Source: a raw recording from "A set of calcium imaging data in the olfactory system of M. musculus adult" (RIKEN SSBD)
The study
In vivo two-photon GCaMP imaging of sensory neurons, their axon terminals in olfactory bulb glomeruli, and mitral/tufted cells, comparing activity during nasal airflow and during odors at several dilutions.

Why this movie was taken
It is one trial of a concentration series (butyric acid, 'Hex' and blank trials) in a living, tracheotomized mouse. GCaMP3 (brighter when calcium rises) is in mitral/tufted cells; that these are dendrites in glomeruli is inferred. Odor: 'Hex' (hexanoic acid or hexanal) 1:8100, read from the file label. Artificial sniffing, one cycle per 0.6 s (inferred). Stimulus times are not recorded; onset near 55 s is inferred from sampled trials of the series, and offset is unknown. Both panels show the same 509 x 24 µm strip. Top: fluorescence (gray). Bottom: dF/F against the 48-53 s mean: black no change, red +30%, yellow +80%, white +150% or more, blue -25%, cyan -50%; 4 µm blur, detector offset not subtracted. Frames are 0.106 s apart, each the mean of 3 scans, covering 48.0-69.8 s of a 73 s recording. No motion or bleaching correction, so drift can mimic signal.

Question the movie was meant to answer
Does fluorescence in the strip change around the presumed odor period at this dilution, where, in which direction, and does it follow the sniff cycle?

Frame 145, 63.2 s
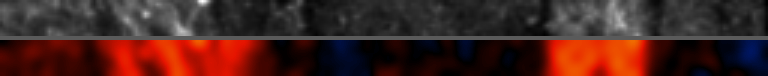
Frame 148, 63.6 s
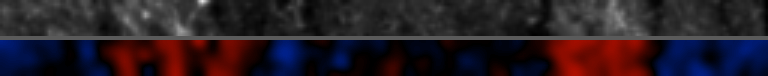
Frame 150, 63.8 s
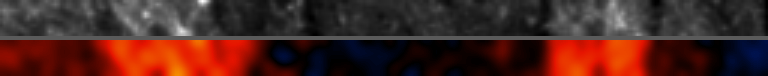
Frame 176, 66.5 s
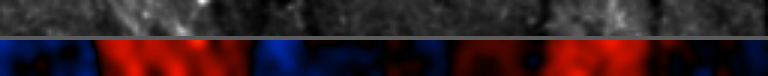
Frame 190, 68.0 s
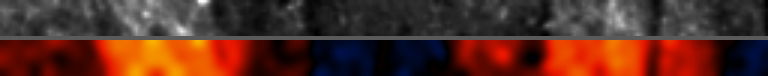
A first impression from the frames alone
Late sniff-paced activity recruits glomeruli one after another over several seconds and has not declined at the movie's end. The bright far region is clearly active at 62.9 s and the patch pulses from 63.2 s. The region nearest the middle becomes weakly positive around 65-66 s. The compartment beyond the last gap is below or near baseline until about 66.5 s and is clearly positive from 67.9 s. Both late joiners are still elevated at 69.8 s. Simple odor washout predicts shrinking activity and loss of weak glomeruli, not recruitment. Recovery of adapted receptors with some odor left, slow release from inhibition, or a slow excitability increase could each produce it. The 1:2700 trial has a different late pattern, so variability is a concern.

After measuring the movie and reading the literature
Smell-driven activity dips, then regrows after odor ends
In one mouse's olfactory bulb, some odor-excited glomeruli dimmed when the odor response ended and then brightened again over the next few seconds, still pulsing with each sniff; this happened in all four odor trials examined but not in the one no-odor trial, and which glomeruli did so changed with odor and dilution.

The tests that would settle the cause come first: no odor sensor, receptor-terminal imaging, stimulus log or sniff pause exists for these files. What follows is one mouse and one trial per dilution.

Mitral and tufted cells here pulse with every artificial sniff even before odor. During hexanoic acid or hexanal at 1:8100 several glomeruli brighten for 6-7 s. When that response ends near 62 s they dim, and four of eight measured regions then regrow: patch 0.25 to 0.69, far region 0.32 to 0.66, region nearest the middle 0 to 0.30, compartment beyond the last gap -0.05 to 0.31. Counting all movies with one criterion, regrowth occurs in 9 of 32 odor region-trials, at least one in each of four odor trials, and in 0 of 8 regions of the blank. Drift, saturation, averaging of three scans and the baseline division do not explain a glomerulus-shaped rise lasting seconds; axial drift was not tested.

Two parts of the claim fail. Activity has not simply failed to decline: the far and near regions are falling after 66.4 s and the patch is flat, though all stay above baseline. The excerpt omits the last 3 s. And glomeruli do not clearly join one by one: near and last leave their troughs together at 63.4 s and climb at different speeds. The order changes in the 1:2700 trial.

The regrowing set is specific. At 1:2700 the far region only returns to baseline. After butyric acid only the near region regrows, in both dilutions, while most excited regions fade, so a vapor re-rise acting equally everywhere does not fit those trials.

Sniff phase was meant to tell odor-driven from airflow-driven pulses, and it is mixed. In the last compartment late pulses are closer to odor phase in both Hex trials. But that is 2 of 9 cases; 5 are closer to airflow phase and 2 cannot be separated. I therefore lowered the residual-odor account to about 45%: glomeruli adapted or inhibited by the stimulus recovering their response to a little remaining odor. Rising airflow gain and release from inhibition remain serious rivals.

The nearest paper opened, PMC13066794, shows persistent post-odor patterns in mitral/tufted glomeruli, but mostly inverted. Regrowth of excited glomeruli themselves is what may be left as new, and ordinary adaptation with residual odor could produce it. The source paper could not be read. A real but modest result.

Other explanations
1. Slow rise in gain of ordinary airflow pulses, with or without release from inhibition, about 20%. For: 5 of 9 phases nearer airflow. Against: 'last' in 2 of 2 regrowing cases; butyric 'near' late phase is 49° from airflow phase and much larger than its pre-odor pulse (0.30-0.38 against 0.03).
2. Release from lateral inhibition or rebound with no odor left, about 17%. For: 'near' rises in butyric trials while neighbors decay; 'left', suppressed by Hex, overshoots to 0.18 in both Hex trials. Against: all 9 regrowing cases were excited, not suppressed, during odor.
3. Vapor rising again, about 15%. Unmeasured. Against: in butyric trials 'near' rises while the middle, 'dim' and 'last' fall, so a re-rise acting equally on all is excluded there; it remains possible for the Hex trials.
4. Drift, focus or spontaneous change, about 3%. Butyric 1:100 has more jitter (up to 0.6 px), but 'near' also rises in the steadier butyric 1:300.
5. Simple monotonic washout: contradicted in the 9 cases, but fits most butyric-excited regions.

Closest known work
Nearest: PMC13066794 (2026; passages opened). Same: mouse mitral/tufted dendrites in glomeruli, GCaMP6f, odor-specific activity persisting seconds or longer after odor. Differs: its post-odor pattern is inverted (ON glomeruli suppressed, others activated). Left as possibly new: trough and regrowth of ON glomeruli themselves, with sniff phase and a dilution-dependent set; the paper says concentration effects remain to be tested. I read passages, not every trace.
PMC3578271 (passages): OFF and inhibited juxtaglomerular neurons; different cells.
PMC3610170 (passages): mitral/tufted GCaMP2; apparent offset responses from sniff bursts; here the sniff rhythm is regular.
PMC6397952 (passages): mitral/tufted responses to concentration steps within a sniff; much faster.
PMC4585128 (abstract only): habituation after 30 s odor, attributed in its title to reduced peripheral input.
PMC4672005 (abstract only): adaptation and concentration affect mitral/tufted responses similarly.

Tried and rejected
In-plane motion, repeated frames, saturation: rejected. Spill from a bright neighbor: rejected by sharp borders and quadrants. Flow switch alone: disfavored, blank 0 of 8. My own generalization that late pulses are odor-phased: came out against, 2 of 9. Strict sequential recruitment: weakened. A far-region trough at 62.4 s in a check was a window-edge effect; a check gives 62.2 s. Another movie was requested and unavailable.

